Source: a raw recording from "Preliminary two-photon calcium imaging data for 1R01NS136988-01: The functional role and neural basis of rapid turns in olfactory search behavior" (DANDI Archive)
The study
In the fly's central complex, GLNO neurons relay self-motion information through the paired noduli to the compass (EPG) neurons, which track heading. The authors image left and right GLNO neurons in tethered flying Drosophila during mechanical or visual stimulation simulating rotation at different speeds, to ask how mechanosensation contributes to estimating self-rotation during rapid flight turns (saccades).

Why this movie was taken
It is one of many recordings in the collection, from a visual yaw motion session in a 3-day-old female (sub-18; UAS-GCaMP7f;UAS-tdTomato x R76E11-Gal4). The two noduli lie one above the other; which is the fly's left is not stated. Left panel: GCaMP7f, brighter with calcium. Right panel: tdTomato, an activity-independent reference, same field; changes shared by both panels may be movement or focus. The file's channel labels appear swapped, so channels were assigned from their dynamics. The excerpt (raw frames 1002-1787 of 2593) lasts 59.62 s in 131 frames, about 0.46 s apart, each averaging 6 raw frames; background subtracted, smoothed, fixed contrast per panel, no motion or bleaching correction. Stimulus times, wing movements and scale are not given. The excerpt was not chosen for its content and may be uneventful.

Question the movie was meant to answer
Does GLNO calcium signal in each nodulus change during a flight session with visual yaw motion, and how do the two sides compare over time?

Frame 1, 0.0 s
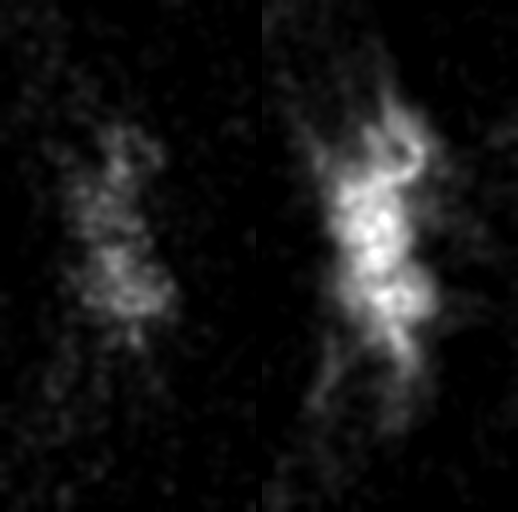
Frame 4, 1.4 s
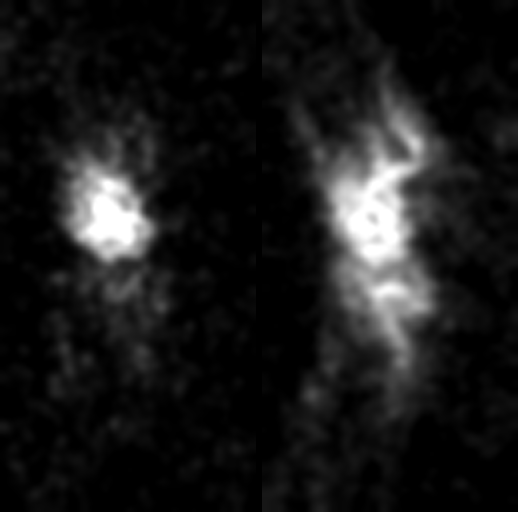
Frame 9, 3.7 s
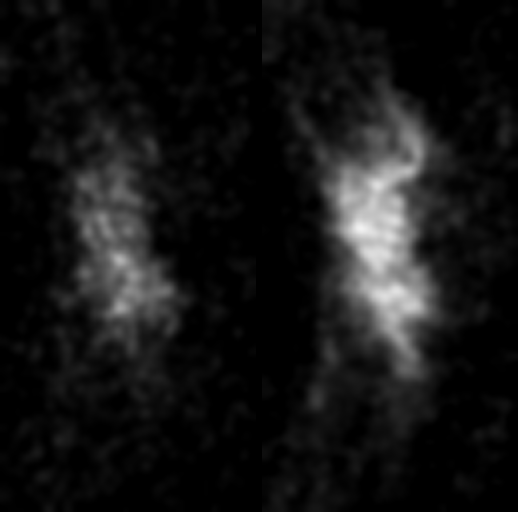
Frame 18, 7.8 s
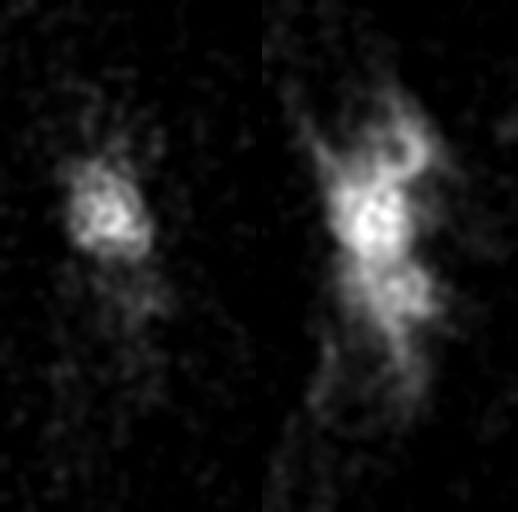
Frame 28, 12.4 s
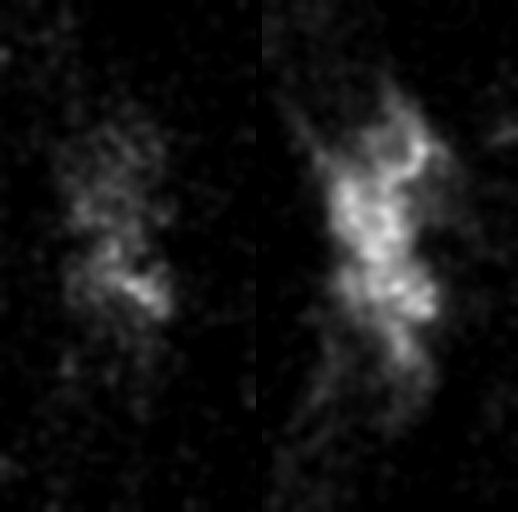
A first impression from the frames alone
The left-right alternation repeats on a clock of about 12.5 s: balance, short upper phase, lower phase, long upper phase. My notes treated the switches as irregular, but their times repeat. Lower-dominant phases begin at about 4.1, 16.5, 28.9, 41.7 and 54.1 s (gaps 12.4, 12.4, 12.8, 12.4 s) and end at about 5.5, 18.3, 31.2, 44.0 and 56.4 s. Each is preceded by a shorter upper phase (onsets 1.4, 14.2, 26.1, 38.5, then about 50.9 s) and followed by a longer one (7.8, 21.1, 32.1, 44.9, 57.3 s). The quiet or weakened slots at about 12.4-13.3, 25.7, 37.6-38.1 and 50.4 s fall on the same schedule. Five cycles agreeing to about one averaged frame are hard to get from free steering or noise. Inference: GLNO input is probably locked to a repeating stimulus, presumably the visual yaw programme, though a rhythmic behaviour could also do it. The two upper phases per single lower phase also explain most of the threefold upper bias, so that bias may lie in the stimulus sequence and not in unequal GLNO excitability.

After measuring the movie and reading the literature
Fly turn-sensing neurons follow a shared 12.5-second clock
In four of four recordings of flying fruit flies viewing turning scenes, left and right self-rotation neurons alternate on a cycle of about 12.5 seconds aligned to the start of recording, so the rhythm probably comes from the visual stimulus, although no stimulus log was available to prove it.

The test that would settle the cause, comparison with the stimulus log and wing record, cannot be run, because neither is in these files. What follows rests on the activity alone.

GLNO neurons provide input to the PEN cells that shift the fly's compass. In this fly the two noduli alternate, and the first reader proposed a clock near 12.5 s. That is seen: 5 of 5 lower-dominant phases begin on a 12.54 s schedule with 0.15 s scatter, and the best folding period far exceeds surrogates. Averaging is not the cause: main was recorded at another frame rate yet has the same period in seconds, and measured motion is small. Some details were overstated: the start of the long upper phase varies, and the last quiet slot is only a slight dip.

Is the clock outside the fly? All 4 of 4 visual-yaw movies peak at 12.35-12.75 s. Folded from recording start with no adjustment, 6 of 6 pairs correlate at 0.68-0.80 (random-phase p=0.0012, or 0.006 with period free). Leaving out each movie in turn, the best alignment is within 0.5 s of zero in 4 of 4, though each test alone is weak. The visual template scores about zero in 2 of 2 mechanosensory movies. Freely steering flies should not share a phase tied to acquisition; a programme launched with acquisition would. I put entrainment by the visual programme at about 88%.

Several measurements count against a simple reading. Sub-27 repeats better at 25 s than at 12.6 s. Sub-09, a mechanosensory session, repeats at 38.65 s (p=0.004), so these sessions may have their own schedules and do not show what unstimulated GLNO does. Sub-29's green background has slight periodicity near 12.85 s (R2 0.19).

Sub-19 and sub-04 have nearly identical reference anatomy (r=0.995) but different activity. They are probably one animal under two subject numbers: users should not count subjects as independent flies.

Untested: whether retinal motion or the steering it provokes drives GLNO, and which yaw direction drives which nodulus. The claim that the upper bias lies in the stimulus sequence is not supported as stated: 3 of 3 other visual movies with the same clock lack it (0.48-0.52 against 0.73), although sub-27 resembles main after scaling.

A locked response is what the session was designed to evoke. The nearest paper opened shows P-EN noduli signals tracking walking turns; locust columnar nodulus neurons are tuned to yaw. What remains new is GLNO itself, in flight, in four movies, with a recoverable schedule of about 12.5-12.6 s per cycle.

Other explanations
1. GLNO follows optomotor steering entrained by the same programme. Not separable without wing records; about 45% that steering contributes substantially.
2. Self-generated rhythmic steering, no external clock. Against: phase tied to recording start across four sessions, p=0.0012-0.006. The strong alternation in mechanosensory sessions is not clean evidence for free alternation, since those sessions were also stimulated and sub-09 repeats at 38.65 s. About 5%.
3. Rig or imaging artefact. Against: antiphase between noduli; same period in seconds at two frame rates; green background R2 0.01 in main (though 0.16 in sub-29); absent at 12.5 s in mechanosensory sessions. About 4%.
4. Chance from few episodes: surrogate p at most 0.003 in 4 of 4. Under 1%.
5. A repeating non-yaw element of the visual session (for example pattern or light change). Opponent noduli make it less likely; about 3%.
Secondary claim, upper bias due to the stimulus sequence: not supported as stated. Upper exceeds lower in 0.73 of frames in main but 0.48-0.52 in 3 of 3 other visual movies. For it: after scaling, main is 0.62 and sub-27 0.60 (others 0.50-0.52), and peak G/R is similar in main, 0.250 and 0.223. Upper tdTomato is about 1.5 times the lower, so baseline or expression contributes to the raw bias.

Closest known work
Nearest: PMC5440168 (opened, passages), Turner-Evans 2017. Same: left and right noduli calcium tracking rotation with opponent sides. Differs: P-EN neurons (GLNO targets), walking flies, darkness or closed-loop stripe. Left as new: GLNO itself, in flight, in visual-yaw sessions, with a session-locked 12.5 s schedule.
PMC10175609 (opened, passages): locust columnar neurons innervating the noduli are tuned to simulated yaw direction in timed motion/stationary trials; names GLNO as the fly counterpart of TN cells. Differs: species, cell type, electrophysiology, not flying.
PMC9477501 (opened, passages): connectome, GLNO provides input to PEN neurons; anatomy only.
PMC10705278 (opened): returned no GLNO or R76E11 passages; not relevant.
PMC10354172 and PMC7793622 (not opened; openings only): optic-flow input to the bee central complex; airflow tuning of ventral P-FNs.

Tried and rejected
Comparison with stimulus log, wing record and all 2593 raw frames: impossible, not supplied.
First landmark registration failed (vertical shift SD zero); replaced by a tracker checked with imposed shifts.
A clock-free mechanosensory control: rejected. Sub-09 repeats at 38.65 s (r=0.69, p=0.004; sub-04 0.41 at 38.25 s, p=0.28). Sub-04 also folds at 19.2 s (R2 0.42, p=0.014) and sub-09 at 12.95 s (R2 0.35, p=0.48). The two do not agree in absolute time (r=-0.19), so no shared mechanosensory clock is claimed. Both lags near 38.4 s leave at most 21 s of overlap.
A fixed three-part pattern common to all visual flies: only partly holds. Main and sub-27 match best (0.91 at 0.75 s shift); sub-19 and sub-29 show one broader lower-dominant interval.

